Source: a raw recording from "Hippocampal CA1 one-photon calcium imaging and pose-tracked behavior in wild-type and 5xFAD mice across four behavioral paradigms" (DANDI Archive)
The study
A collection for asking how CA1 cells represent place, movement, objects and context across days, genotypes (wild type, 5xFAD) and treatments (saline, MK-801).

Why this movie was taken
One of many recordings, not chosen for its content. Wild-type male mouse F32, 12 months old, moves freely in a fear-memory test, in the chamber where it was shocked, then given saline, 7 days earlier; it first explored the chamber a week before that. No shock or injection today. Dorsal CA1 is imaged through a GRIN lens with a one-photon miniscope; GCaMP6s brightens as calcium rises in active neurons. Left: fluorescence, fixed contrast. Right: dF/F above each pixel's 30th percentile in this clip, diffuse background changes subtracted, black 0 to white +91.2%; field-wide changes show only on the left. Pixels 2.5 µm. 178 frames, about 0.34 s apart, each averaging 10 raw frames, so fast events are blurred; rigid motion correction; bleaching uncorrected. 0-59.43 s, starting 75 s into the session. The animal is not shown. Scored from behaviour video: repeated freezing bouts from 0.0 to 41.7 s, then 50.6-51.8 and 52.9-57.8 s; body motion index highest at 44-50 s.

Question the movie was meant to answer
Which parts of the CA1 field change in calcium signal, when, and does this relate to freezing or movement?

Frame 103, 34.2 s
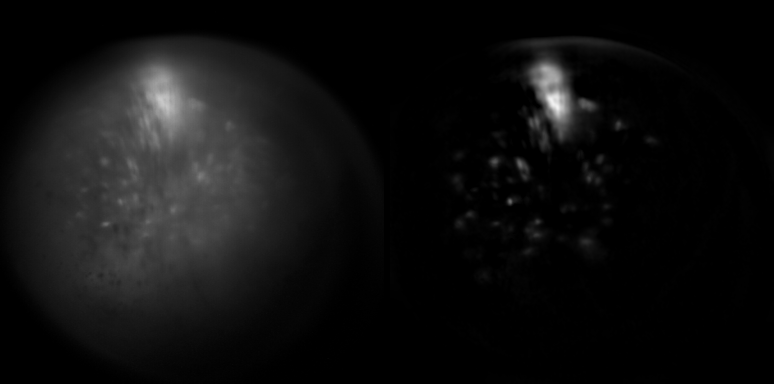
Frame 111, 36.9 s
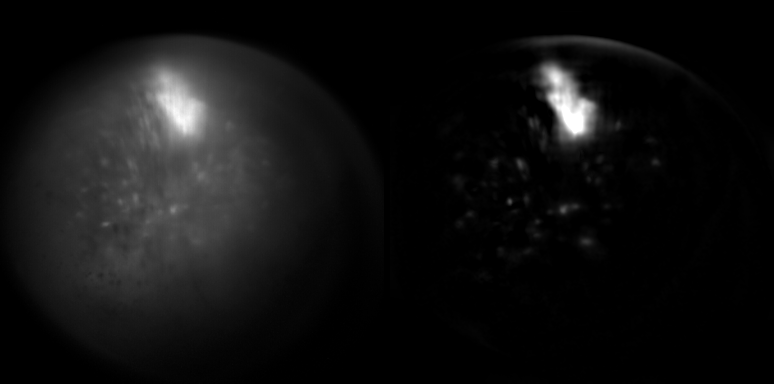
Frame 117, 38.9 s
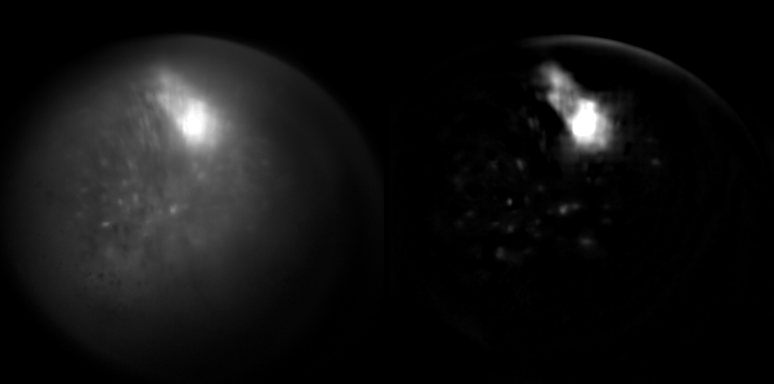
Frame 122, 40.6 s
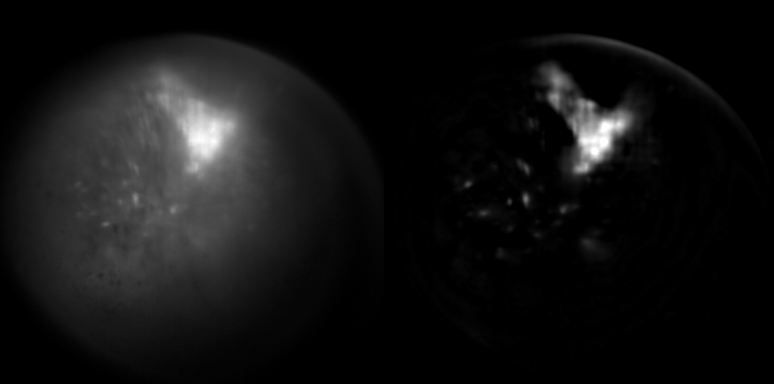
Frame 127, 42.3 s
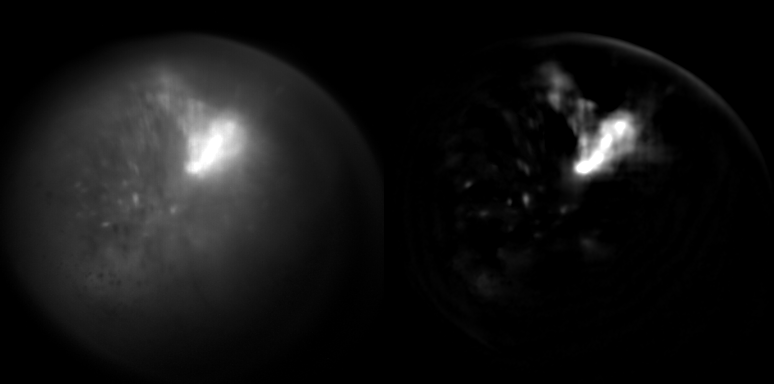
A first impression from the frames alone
A slow local calcium wave crosses more than 400 µm of CA1 in a freely moving wild-type mouse, at a pace unaffected by freezing or movement. Frames: a patch, then a bar about 200 µm long, keeps igniting new tissue at roughly 20 µm/s from about 34 to 54.7 s, while tissue behind it dims into separate spots. It is plain in raw fluorescence, and its pace does not change at the freezing and movement transitions. Known: hippocampal microwaves after viral, synapsin-driven indicator expression have a similar width and speed (PMC11265795). Inference: this may be the same class of event under a CAG promoter. If so, it would contaminate place, context or freezing analyses, because hundreds of µm of tissue become active without a matching behaviour.

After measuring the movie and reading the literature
Slow calcium wave crawls across one mouse's hippocampus
In one normal mouse, one patch of raised calcium crept about half a millimetre across the hippocampus in about 20 seconds while the animal froze, moved and froze again, resembling an aberrant event known to follow virus-delivered calcium sensors.

The tests that would establish cause could not be run: there is no field recording, cell marker, histology or dose comparison. The repeat test came out negative: 0 of 5 other one-minute clips, including this mouse two weeks earlier, shows such a wave. What follows describes one wave in one mouse.

That wave is real. A bright patch appears at the upper margin of CA1 at about 33 s and moves right and down, fading after 55 s. The front covers about 500 µm in 21 s, 22 µm/s. It measures 156 x 114 µm at half-maximum and 300 x 254 µm at 10% of peak. Peak times form a smooth surface that, fitted on half the blocks, predicts the other 50 with R2 0.95. 47 of 62 cell-scale spots keep the order within 3 s, against 15 expected; 15 do not.

Processing is unlikely to have made it. Each frame averages 10 raw frames, about 0.34 s, in which the front moves about 7.5 µm; averaging blurs fast spikes and may hide faster structure, but cannot create a 20-s ordered delay. The raw panel was used, not the filtered one, which bypasses the background filter. Residual motion is at most 0.2 px. One-photon haze widens the patch. Clipping in 18 wave frames lowers peak heights. The one-minute excerpt limits incidence, and shows neither the end of the third patch nor the rest of the session. Full-rate frames were not available.

Only 1 of 3 bright patches travels far; the others move about 30 and 55 µm. Pace varies from 6 to 27 µm/s. Speed was 18.4 µm/s in freezing and 16.8 otherwise (p 0.75), and did not follow body motion (Spearman 0.08, 10 bins). No coupling was detected, but one wave cannot show independence.

The nearest paper opened, PMC11265795, describes AAV-related microwaves of 200-300 µm and 5-25 µm/s at the same titre. The match in speed, confinement and plateau makes this the best explanation, at about 70%. Against it are the CAG promoter, the narrower half-maximum width and the lack of repeats. The kainate wave is about seven times faster. The trail shows the same fine pattern as before the wave (r 0.63-0.65), which fits already visible cells but does not identify their type.

The dataset record does not mention such events. What is left as new is one candidate case under CAG, in a freely moving mouse with scored freezing. Whether place or freezing analyses are affected was not tested; screening full sessions would be the next step.

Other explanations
- Local epileptiform event or spreading depolarisation (about 15%). For: slow ordered front, large rise, no field recording to exclude it. Against: the kainate CA1 wave spreads at about 1 cm/min, or 167 µm/s, about 7 times faster; this zone stays confined, and tissue returns to its earlier brightness within about 10-20 s.
- Astrocyte calcium wave (about 8%). For: CAG is not neuron-specific and the speed is plausible (established knowledge). Against: the trail's fine pattern matches the pattern before the wave in all 3 track regions tested (r 0.63-0.65 with the pre-wave mean, 0.46-0.52 with the pre-wave maximum; highest shifted control 0.28). This shows the same structures, but static expression could also give it; it does not identify cell type.
- Unknown or physiological sequence (about 5%). For: 0 of 5 repeats, cause untested. Against: dense recruitment in anatomical order at above 200% dF/F.
- Motion, focus or processing (under 2%). For: small residual shifts correlate with wave position (-0.48 and -0.39), and far-field spot contrast falls (3.75 to about 2.8-3.2). Against: shifts are at most 0.2 px against some 150 px of travel, and a focus change would not give an ordered local front.

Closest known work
Nearest, opened: PMC11265795 (Masala et al. 2024).
- Same: CA1, AAV GCaMP6s at about 1e13 vg/ml, wild-type mice, confined slow waves recruiting neighbours, 5-25 µm/s, plateau-like.
- Different: synapsin promoter, AAV1 or AAV9, two-photon through a window; here AAV-DJ, CAG, one-photon GRIN lens, free movement with scored freezing. The authors leave other promoters open and did not evaluate effects on physiological activity.
- Left as new: one candidate case under CAG, in a freely moving mouse, with behaviour scored alongside.

Passages opened: PMC4770289. Kainate-induced CA1 wave, one-photon, freely behaving mice. Different: convulsant, across the field, about 1 cm/min, dissipating over 1-3 min.

Search openings only: PMC5604087, interictal-like events in GCaMP6 transgenic lines; PMC6418290, kainate signals by fibre photometry.

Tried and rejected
- Path-based rank correlation (1.0): circular; replaced by the block surface, held-out blocks and spot counts.
- Blob tracking at 15-30% gave long tracks in F20, F30 and the main movie by merging blobs; not used.
- F20 surface fits up to 0.57 come from clusters active at different times; not counted as waves.
- Suppression by the wave: far-field spot contrast fell, but was already falling and haze rose; no claim.
- "Pace unaffected": narrowed to no coupling detected in one wave.
- "Recurs within the minute" as a travelling wave: withdrawn; the other 2 patches moved about 30 and 55 µm.
- "Clipping only in the earlier patch": withdrawn.

